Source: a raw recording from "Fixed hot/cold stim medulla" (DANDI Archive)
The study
Live larval zebrafish were imaged by two-photon microscopy while water flowing past them was warmed and cooled, to ask how neurons of the medulla represent hot and cold. Optical planes were recorded one after another, each during its own run of the same temperature sequence.

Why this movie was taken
It is one plane (index 15) of many from fish 92, 5 days old, nac -/-, Elavl3-H2B:GCaMP6s, aimed at the medulla; neighbouring regions may be included. The indicator is in neuronal nuclei; each small spot is a nucleus, brighter when its neuron is active. One grey panel, 171 frames, each a 6.3 s average, 0-1068 s, 0.893 µm per pixel. Approximate temperature: 24.5 °C at start; 18.9 by 78 s; 24.5 by 105 s; 29.2 by 163 s; 27.7 by 194 s; 32.2 by 217 s, held near 31.7 to 306 s; 18.0 from 411 to 497 s; about 24.5-24.8 from 543 to 629 s; about 31.2 from 664 to 737 s; 25.4 by 806 s; near 18 from 920 to 977 s; 27.6 from 1010 to 1026 s; 24.7 by 1052 s; 28.1 at end. Averaging hides fast events; signal is dim, with photon noise, smoothing, and no motion or bleaching correction. Focus may drift; orientation may be rotated or mirrored.

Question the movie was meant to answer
Does nuclear fluorescence in this plane change with water temperature, and if so where and when?

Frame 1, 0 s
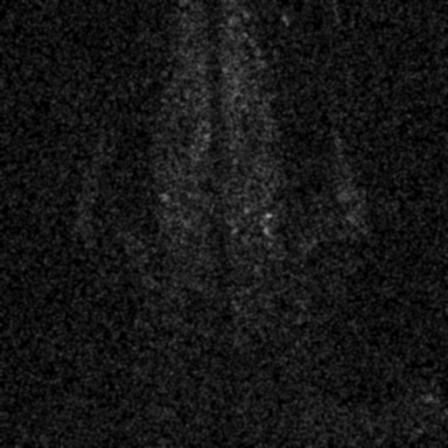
The tissue is the brain of a 5-day-old zebrafish larva, in a plane aimed at the medulla, where neurons lie in paired columns on either side of the midline. In larval zebrafish, sensory neurons of the trigeminal and dorsal root ganglia detect skin temperature, partly through TRP channels, and hindbrain circuits turn this input into signals for heating and cooling that adjust swimming. When a neuron fires, calcium enters, reaches the nucleus and brightens the H2B-tethered GCaMP6s. Nuclear calcium and this slow indicator lag and smooth the spiking, so sustained firing should show better than brief bursts. Warming and cooling the water will test which neurons follow heat, cold or temperature change.

At about 24.5 °C, before the first cooling, most neurons sit near a dim baseline: two faint columns of nuclei flank a dark midline, with thinner cell bands farther out on both sides. The dark zones between them are probably neuropil, which lacks labelled nuclei. A few nuclei stand out, especially a close pair in one medial column with no equally bright partner across the midline. They may be spontaneously active or simply express more indicator; one frame cannot distinguish these, nor show any tuning to temperature.

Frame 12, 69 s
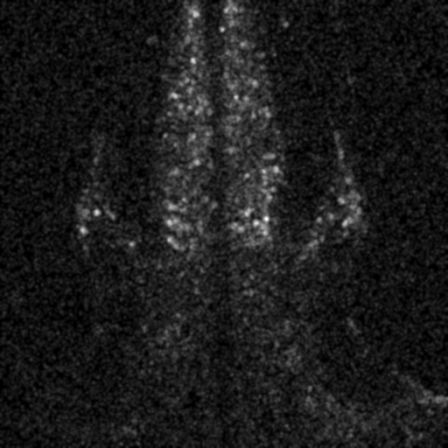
Neurons on both sides of the brain become more active as the water cools toward 19 °C, a first sign of a cold or cooling response. Little changes until about 38 s, near 23 °C. Nuclei at one end of the medial columns and along their length then brighten, steeply from 57 to 69 s, and the lateral bands climb in step with them rather than later. Many nuclei stay dim beside bright ones, which fits recruitment of a subset.

Cold-sensitive skin afferents probably drive this through hindbrain relays, though increased swimming or arousal could recruit the same cells. The slow climb fits accumulating nuclear calcium, so absolute cold and falling temperature cannot yet be separated. Cold also slows calcium clearance and alters the indicator. The tissue has slid about 3-4 µm along its length since the start and its nuclei look sharper, so a focus shift may add to the rise.

The close pair stayed visible before this rise and now sits within a bright cluster matched across the midline, so its initial asymmetry did not reflect a one-sided population.

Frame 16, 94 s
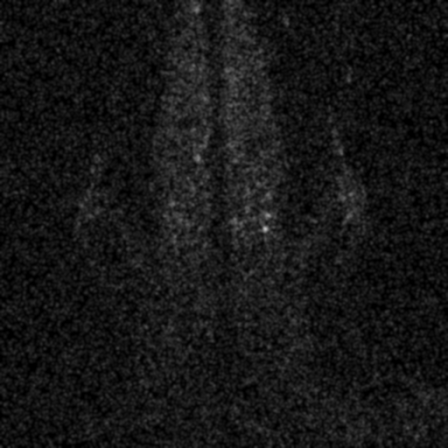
The cold-associated response peaks and then collapses as the water turns from cooling to warming. Neurons along both medial columns and in the lateral bands are brightest at 75 s, just before the coldest point near 78 s. They already dim at 82 s, and by 94 s most are back near baseline, although the water is probably still only about 22 °C. Cold drive probably falls quickly once warming begins, letting nuclear calcium clear; the slow indicator should delay the visible fall. Neurons tuned to falling temperature would behave this way, but so would cells that fire only below a cold threshold.

The close pair remains among the brightest nuclei at 94 s, again without an equal partner, so high indicator expression or ongoing activity is likelier there than a purely cold-driven signal.

At 75-82 s, cells also appear in an arc linking the lateral bands toward the midline, then fade. This could be recruitment, but a focus shift could bring them into view and exaggerate the general loss of sharp nuclei.

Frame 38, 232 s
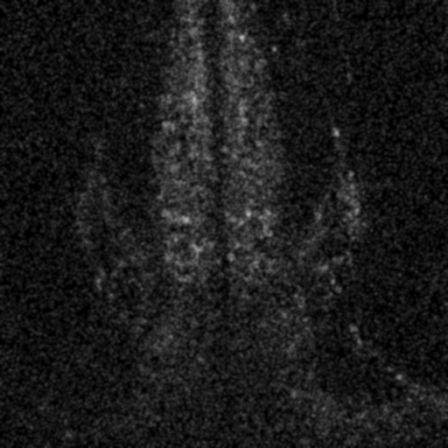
Neurons on both sides of the brain brighten again as the water heats to about 32 °C, first strongly in one column and then in the other. The first warming, to about 29 °C, recruits no such population: the few medial nuclei bright at 119-138 s belong to the mild hold near 24.4 °C, and the tissue is dimmest near 163-170 s. Every region rises slightly at 195 s, when the water is still near 27.8 °C and only starting to warm, which a swim, arousal or displacement explains better than a heat threshold. At 214 s a cluster in the narrow half of one column flares; at 220 s the opposite column brightens; by 232 s the response spans both columns.

Left and right hindbrain groups alternate during turning sequences in larval zebrafish (PMC4841782), so heat-evoked swim attempts are plausible alongside heat-sensitive skin input.

Warmth usually dims GFP-based indicators, but focus matters. From 75 to 163 s the tissue slid about 6 µm along its length, and in another plane of this fish heat brings visibly different anatomy into view. The arc cells at 207-232 s may therefore be exposed rather than newly active.

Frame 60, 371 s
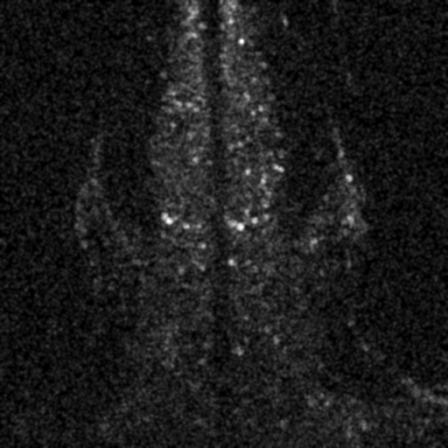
The brain enters the second cooling with a new set of active neurons. While heat is held near 31.7 °C, the wider response does not build, and arc cells and one bright lateral nucleus fade by 276 s. A transverse row of neurons in both columns, invisible at 214-226 s, emerges from 232 to 245 s in the same steady heat. This exchange fits tissue settling into a different plane better than a new response to constant temperature, although heat adaptation could contribute.

Cooling from 306 s recruits few extra cells by 346 s, but the row responds: its cells grow about 1.7-fold brighter from 302 to 358 s, while the water falls only to about 25 °C. Sensitivity to falling temperature could drive this, as could the slow return of the tissue, by about 4 µm, toward its earlier position; pure heat or pure cold tuning fits poorly.

By 371 s, near 23 °C, many discrete nuclei have brightened along the medial columns, slightly more in one column than the other, and in the lateral band on that side. For these cells, the long delay argues against drive by falling temperature alone; they may need colder water, or nuclear calcium may accumulate slowly. A tilted plane could exaggerate the one-sidedness.

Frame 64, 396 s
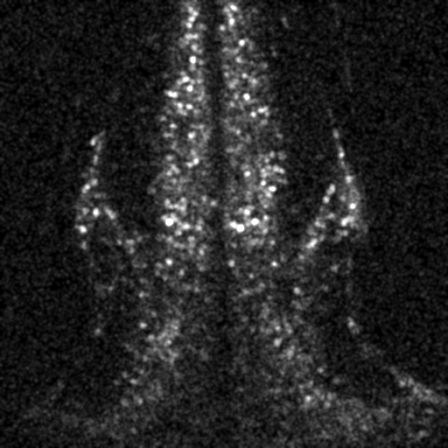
The cold response becomes widespread and bilateral as the water nears its coldest point. Nuclei brighten modestly from 377 to 390 s in both medial columns, the lateral bands and two diverging groups beyond the transverse row. By 396 s many more stand out, including cells along the inner arms joining the lateral bands toward the midline. Both columns have nearly doubled since 371 s and the lateral bands have grown two- to threefold, so the one-sided pattern at 371 s was probably an early or tilted view, not a one-sided population.

The steep rise comes near 20-21 °C in both coolings, which fell at similar rates (about 0.11 and 0.13 °C/s) but began near 24 and 31 °C. That favours neurons or afferents with a cold threshold over neurons driven by falling temperature alone, but slow calcium build-up or cold-evoked swimming could contribute.

The region of the transverse row doubles like its neighbours; its brightest cells already reach the display ceiling, so their firing cannot be compared with the rest. A doubling over about 3 °C is far more than cold alone should do to a GFP-based indicator. A small focus shift could still expose some of the new nuclei.

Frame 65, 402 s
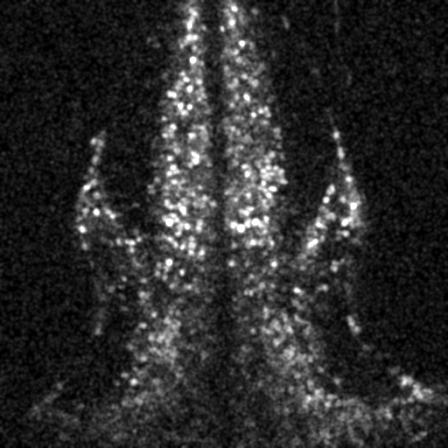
The cold response is still recruiting neurons in every part of the plane. In one 6 s step, as the water reaches about 19 °C, the middle of both medial columns gains about half again, because many nuclei that were dim at 396 s brighten between those already active. The two diverging groups and the inner arms gain as much or more in proportion, the lateral bands about a third, and the narrow end only a fifth. A cluster at the outer edge of one column fills in, and a second band of cells brightens just beyond the transverse row on both sides.

This uneven gain among nuclei that keep their places argues against a large focus shift or a uniform effect of cold on the indicator, although a small axial shift remains possible. The row itself is no control: its brightest cells are already at the display ceiling.

Probably more neurons cross their cold thresholds as afferent drive grows, while slow nuclear calcium accumulates in cells already firing; shared swimming or arousal drive could also synchronise both sides. Because the water is still cooling, only the coming hold near 18 °C can separate absolute cold from falling temperature.

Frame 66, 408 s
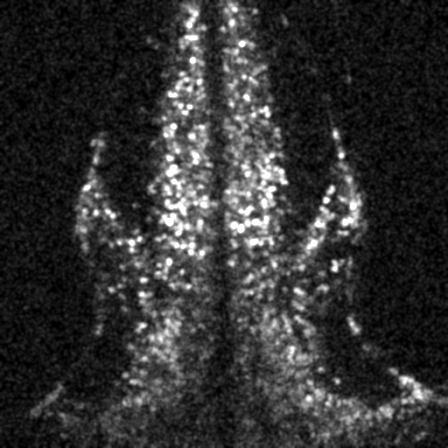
The cold response keeps growing as the water nears 18 °C, and the gain is broad. The middle of the medial columns, the transverse row, the band just beyond it and the diverging groups all rise by about a fifth to a third, while the narrow end and the lateral bands gain only about a tenth and seem to be approaching their limit. Around the row, neurons already active brighten further and dimmer neighbours join them, until separate nuclei merge into bright clusters on both sides. Cells in the lateral arcs, dim until now, gain the most in proportion, over 40%.

The change is not uniform: several nuclei toward the narrow end and in one lateral band dim or soften, while a few cells flanking the opposite end brighten. Beyond the row, some nuclei look stretched on one side, probably because the tissue moved during the average. A slight shift or tilt could therefore explain the scattered gains and losses, whereas the shared rise over nuclei that hold their places fits sustained firing and accumulating nuclear calcium better. Movement could also reflect a cold-evoked swim attempt, which might itself drive these neurons.

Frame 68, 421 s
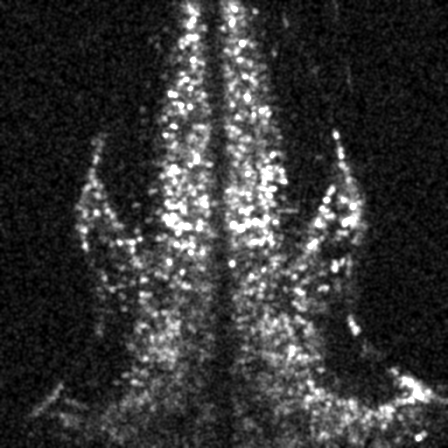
The cold response survives the end of cooling and is at its strongest so far: about 10 s into the hold near 18 °C, neurons in both medial columns are as bright as at 408 s or brighter, and the plane as a whole is roughly fivefold above its level before the first cooling. After the first cooling, many cells were already dimming within about 7 s of the turn to warming. Continued activity here therefore favours neurons that follow absolute cold over those that follow only falling temperature, though slow nuclear calcium clearance, prolonged by cold, could bridge so short a hold.

The transverse row and the outer cluster of one column strengthen by 421 s, as does a discrete nucleus beside the midline just beyond the row, which was already visible and jumps at 415 s. Nuclei toward the narrow end regain definition and the stretched ones look rounder, so the dimming there at 408 s was probably movement rather than lost firing. A thin streak beside one column comes into view at 415 s and persists; the nuclear label rules out a labelled neurite, so it probably marks a slight plane shift, and some newly bright cells may simply have entered focus.

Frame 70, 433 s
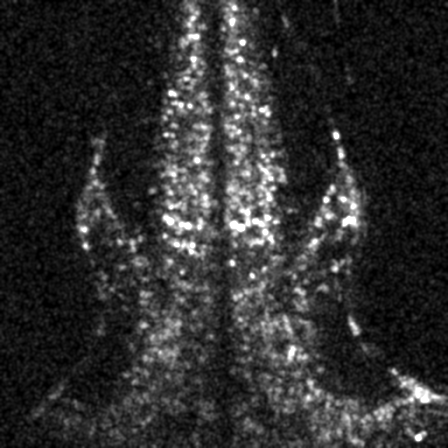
Neurons across the plane lose activity although the water stays near 18 °C, so much of the cold response appears to be transient. Dimming begins by 427 s, and by 433 s, about 22 s into the hold, both medial columns and the diverging groups have lost roughly a quarter of their 421 s signal, the lateral bands 15-25%, and the inner arms and lateral arcs a third or more. Probably their afferents or relays adapt, or they follow falling temperature and their nuclear calcium is now clearing. This weakens the 421 s case for absolute-cold coding in most cells.

The region of the transverse row loses a comparable share, 13-26%. Its brightest cells look unchanged because they sit at the display ceiling, so their persistence does not yet show slower adaptation.

Focus is an unlikely main cause: the tissue moves by less than about 1 µm, and other planes of this fish and a plane of a second fish also fade during the hold. It may add locally, since nuclei beyond the row blur, the thin streak beside one column nearly disappears, and an elongated structure comes into view among the diverging groups.

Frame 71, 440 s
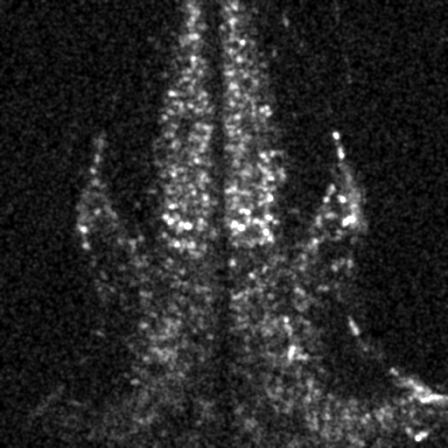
The cold response keeps fading about 29 s into the hold near 18 °C, and the loss is shared. In this one 6 s step, both medial columns, from the narrow end to the transverse row, lose about 18% of their signal; the lateral bands and diverging groups lose a similar share, and the band just beyond the row about a quarter, equally on both sides. Because the water is steady, adaptation of cold afferents or their relays, or loss of drive once temperature stops falling, explains this better than changing cold input. Slow nuclear calcium clearance would spread either decline over many seconds.

The transverse row dims in places, but its brightest members on both sides persist, including the pair beside the midline, and a small cluster just before the row also holds. Sustained cold drive, tonic activity or high indicator expression could maintain them. Focus may add to the loss: one lateral band turns hazier, while the elongated structure among the diverging groups stays bright and a compact spot sharpens near it.

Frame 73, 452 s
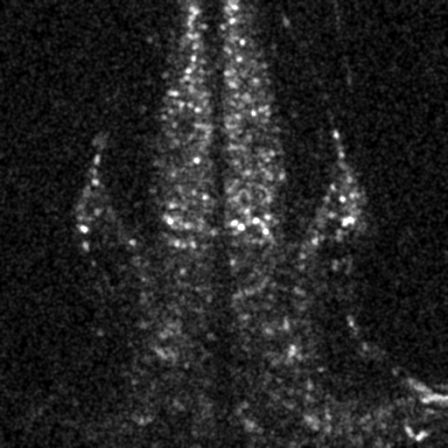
The cold response keeps shrinking about 41 s into the steady hold near 18 °C, except at the narrow end. Neurons through the middle of both medial columns lose about 14% by 446 s and a similar share again by 452 s, and the diverging groups lose about 20% each time, while the narrow-end neurons hold steady. Adapting cold input, or drive that ended when cooling stopped, fits the fading cells; those at the narrow end may adapt more slowly.

The transverse row thins at about the same rate in both columns, and its brightest cells stay lit, as does a nucleus in the middle of one column that now stands out because its neighbours have faded. Forty seconds into steady cold, such cells may carry sustained cold drive, although tonic activity or high expression remains possible. The nucleus just beyond the row brightens at 446 s and dims by 452 s, possibly a brief calcium transient.

Focus may contribute locally: discrete nuclei sharpen in the lateral bands. Ring-like and curved outlines in one column may reflect movement or unlabelled gaps between cells.

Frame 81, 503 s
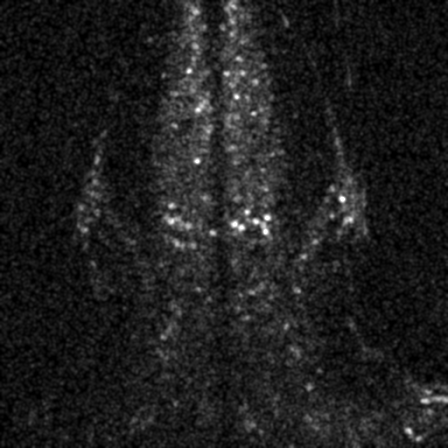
Most cold-recruited neurons settle toward baseline during the hold near 18 °C: through 484 s, the middle of both medial columns, the lateral bands and the diverging groups fade gradually. This strengthens the case for adaptation, or for drive tied to falling temperature, with nuclear calcium clearing slowly in the cold.

At 490 s, still in the hold, neurons in the narrow-end half of both columns brighten together by about a third, and the transverse row strengthens less; the lateral bands and diverging groups barely change. The rise lasts through 496 s and is lost by 503 s, as warming begins. A swim attempt or arousal could recruit both sides at once. Losing a third of the signal in 6 s is compatible with nuclear calcium: a nuclear GCaMP3 fell by half in about 2 s in cultured neurons (PMC4244806). Altered lateral-band outlines at 503 s suggest that movement also contributes, and three other planes of this fish show no comparable whole-plane rise at this time.

The mid-column nucleus and the brightest row cells stay lit through the whole hold, long after most neighbours faded. They may follow absolute cold without adapting, although tonic activity or high expression would look the same here.

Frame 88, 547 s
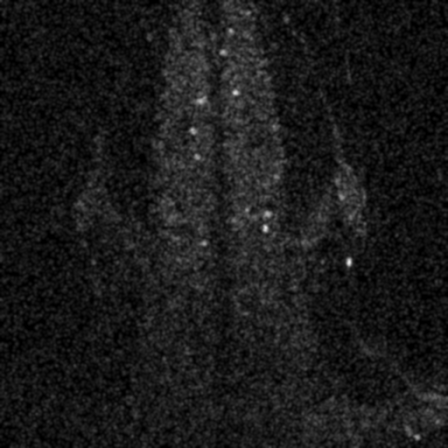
Activity falls toward baseline as the water warms from 18 to 24.5 °C, and no broad warming response replaces the cold one. Neurons of the transverse row, bright throughout the hold, dim on both sides from 509 s, lose most of their signal by 528 s and are near background by 547 s, when the close pair at one outer end still stands out. The lateral bands and diverging groups fade too. The mid-column nucleus loses about half its brightness by 521 s. Loss of cold drive, followed by nuclear calcium clearance, probably explains much of this.

That the row and the mid-column nucleus persist in steady cold and fade on warming weakens the case for tonic activity or high expression: they may have been held active by cold. Focus is the main alternative, because the tissue slides about 3 µm as it warms and another mid-column nucleus appears nearby by 528 s.

Cells at the outer edge of one column brighten from 521 s and peak at 534-540 s, when matching cells light up on the opposite edge; both sides are much dimmer by 547 s. A bilateral transient of this kind could accompany a swim attempt, although displacement could also expose both edges.

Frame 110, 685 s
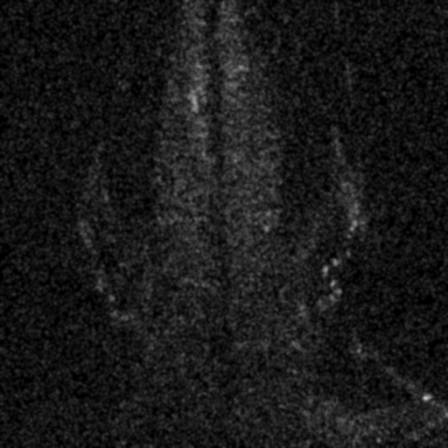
A second heating, to about 31 °C, again evokes activity that favours one side at a time. During the mild hold near 24.5 °C activity stays sparse: cells at the outer edges of both columns flash at 559 and 591 s and are gone within a frame or two, so small bilateral groups fire without a temperature change. As the water warms, a small cluster lights up in one column at 647 s. From 653 to 666 s, at about 29-31 °C, the whole opposite column brightens, including its outer cluster, and its narrow end is still active at 672 s. By 685 s, in steady heat, that response is gone and a cluster in the first column is bright.

The first strong heating also lit one column before the other. Alternating left and right hindbrain activity accompanies turning in larval zebrafish (PMC4841782), so heat-evoked turn attempts are plausible. No tail record tests this, and streaked nuclei at 685 s show that movement contributes.

Arc neurons beyond one lateral band appear by 653 s and remain at 685 s, with a fainter counterpart opposite. Their return near 29-31 °C coincides with another slide of the tissue, by about 3-5 µm, and heat changes the focal plane in a sister recording of this fish, so exposure is likelier than a heat response.

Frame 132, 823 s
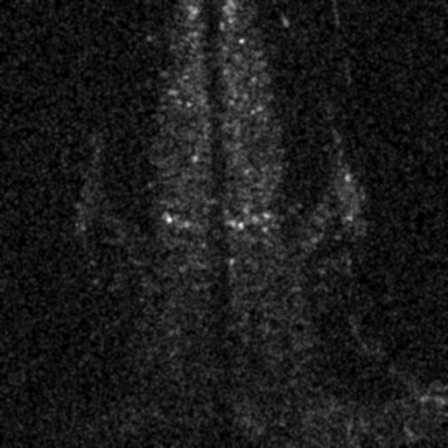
Neurons of the transverse row reappear on both sides by 704 s, while heat is still held near 31 °C, so cold is not required for their signal. Arc neurons seen at 685 s fade as the row and the dark midline sharpen. This exchange in steady heat repeats the one at 232-245 s and fits tissue settling back toward its earlier plane better than new firing.

During cooling, the row strengthens again: its cells climb from about 60% to 90% of the display range between 735 and 785 s and hold there to 798 s, near 26 °C. They fall back to about 60% by 810 s, as the cooling ramp ends at 806 s, although the tissue does not move measurably along its length. The same climb accompanied the cooling from 306 s, so part of the row's signal may follow falling temperature; an axial focus shift remains possible.

Nuclei along the outer edges of both columns stand out at 754 s but not at 760 s, either a brief shared transient or displacement. Scattered nuclei toward the narrow end strengthen from 773 s, yet no broad cold response appears by 823 s, near 25 °C, consistent with most cells needing colder water.

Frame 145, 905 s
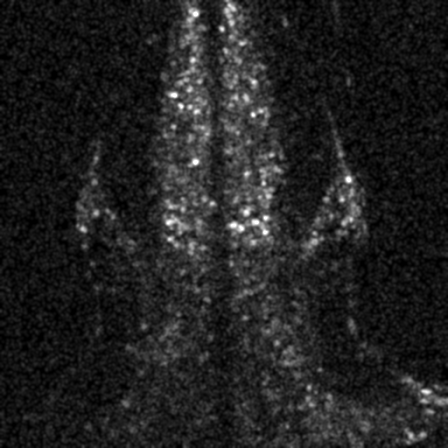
The cold response returns during the third cooling, again as the water approaches 20 °C. From 823 to 867 s the water only drifts near 24-25 °C and activity falls. The transverse row fades with it, from roughly 60% to 25% of the display range, so its earlier brightness during faster cooling could have depended on falling temperature, although focus could also explain the loss.

Rapid cooling resumes at 867 s. The row begins to recover by 880 s, near 23 °C. By 892 s, near 21.5 °C, many nuclei toward the narrow end of both columns brighten, and by 905 s, near 20 °C, more cells join around the row, in both lateral bands and their inner arms, and in the diverging groups. The onset near 20-22 °C in all three coolings strengthens the case for a cold threshold, probably in skin afferents or their relays. The fading during the 18 °C hold suggests that this drive then adapts.

Many nuclei lit at 892 s hold their places at 905 s, which favours calcium accumulating in recruited cells. Sharper outlines and a thin streak newly visible beyond the row mean that a focus shift or cold-slowed indicator may still contribute.

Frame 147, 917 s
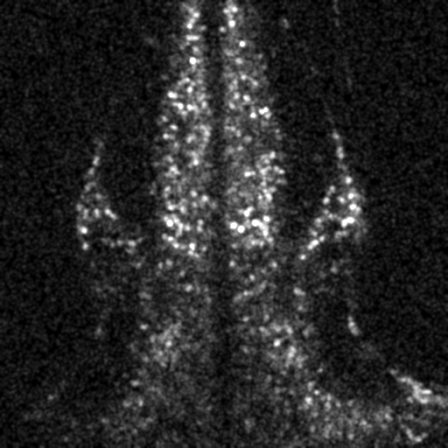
The cold response becomes widespread and bilateral as the water approaches 18 °C. Gains by 911 s are modest and patchy, but by 917 s many neurons have brightened through the middle and outer edges of both medial columns, in both lateral bands, just beyond the transverse row and in the diverging groups. All three cooling ramps fell at similar rates, about 0.11-0.13 °C/s, so rate cannot separate their responses. They began at different temperatures, near 24 °C here and in the first and 31 °C in the second, yet recruitment came near 20-21 °C each time. This favours absolute cold over the amount of cooling, probably with more relay neurons crossing threshold while nuclear calcium accumulates.

The mid-column nucleus, which was dim before this cooling, is already near the display ceiling at 905 s and holds there while its neighbours rise around it. It seems to belong to the cold response and to saturate early.

The transverse row and the thin streak beyond it keep their places, which argues against a large plane shift. But one inner arm turns from a smear at 911 s into discrete nuclei at 917 s, so steadier tissue or better focus probably exaggerates the last step.

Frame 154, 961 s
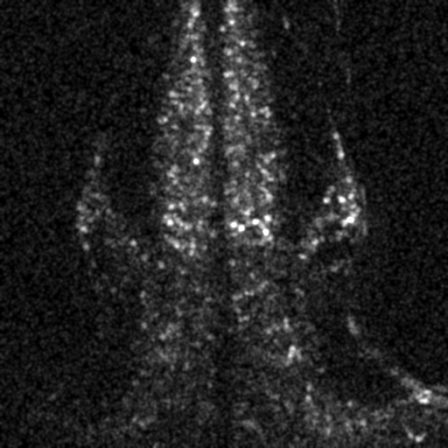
The cold response peaks about 16 s after the water settles near 18 °C, then adapts during the hold, as it did the second time. Neurons in the medial columns and diverging groups climb to a maximum at about 936 s, weaker than the second peak, and are only slightly dimmer at 942 s. They lose about a fifth of their signal by 949 s, and by 961 s, about 41 s into the hold, most have fallen well below their 917 s level.

Decay in steady cold on both holds suggests that cold starts this drive but does not sustain it in most cells. Adapting afferents or relays are likely, with slow nuclear calcium clearance stretching the decline; loss of a falling-temperature signal remains possible.

The thin streak beyond the transverse row is in place at 949-961 s, and other planes of this fish fade in the same hold, so focus alone cannot explain the loss. It may exaggerate one lateral band's greater loss. The row's brightest cells and the mid-column nucleus keep their signal while neighbours dim, as they did in the second hold. Having risen with cooling, they fit a smaller population that follows cold without adapting. Cells briefly sharp beyond the row at 930 s probably reflect displacement.

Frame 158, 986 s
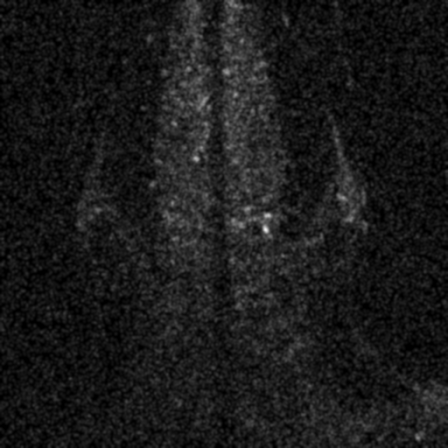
A late rise in the cold hold is followed by a collapse as the water warms. From 961 to 974 s, still near 18 °C, neurons in the narrow-end half of both columns brighten by about a fifth, while the lateral bands and diverging groups keep fading. The same end brightened at 490-496 s, just before the previous warming, so a repeatable late cold response now seems likelier than a chance swim or arousal, although a repeatable tilt of the tissue would look alike, and other planes of this fish show no clear whole-plane rise.

Every region loses about a quarter of its signal by 980 s, just after warming begins, and another third by 986 s, near 20-21 °C. The transverse row and mid-column nucleus, steady through the hold, fall with the rest, as expected if cold had sustained them. This speed is plausible for clearing nuclear calcium: a nuclear GCaMP3 halved in about 2 s in culture (PMC4244806), though H2B:GCaMP6s in cold tissue should be slower. The tissue also slides about 3 µm from 974 to 986 s, and elongated structures far from the columns dim too, so displacement probably adds to the loss. The collapse at each warming fits lost cold drive and does not by itself show coding of falling temperature.

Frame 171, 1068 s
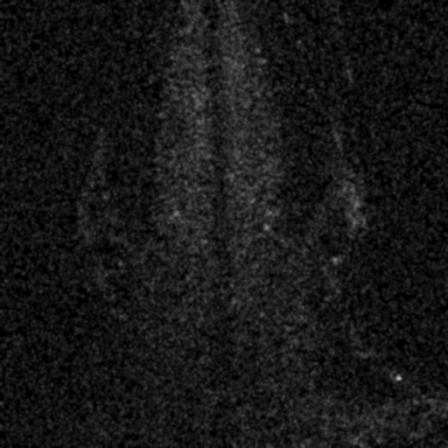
Neurons across the plane stay near baseline as the water warms to 27.6 °C, cools to 24.7 °C and warms again to 28.1 °C, apart from one brief bilateral event. Silence near 28 °C repeats the weak first warming and fits a heat threshold above about 29 °C, although the heat responses themselves remain entangled with focus. At 1037 s, during the dip, cells in the middle of both columns, at the outer edge of one and in one lateral band brighten together, and most are dim again by 1043 s. Similar short flashes occurred in mild water, so a swim attempt, arousal or a jolt explains this better than a graded cooling response.

The dip cools at about 0.11 °C/s, much like the ramps that evoked strong responses, yet recruits no lasting population. That favours cold-threshold drive that adapts over neurons coding falling temperature alone, though a 3 °C dip may be too small or brief for this slow nuclear indicator.

The close pair at the row's outer end is bright at 999 s, weaker by 1018 s, clearer at 1055 s and faint again at 1068 s, while the tissue slides back and forth by about 5 µm with water temperature. Plane shifts therefore probably cause much of this flicker. The isolated bright spot far from the columns at 1068 s cannot be identified from one appearance.

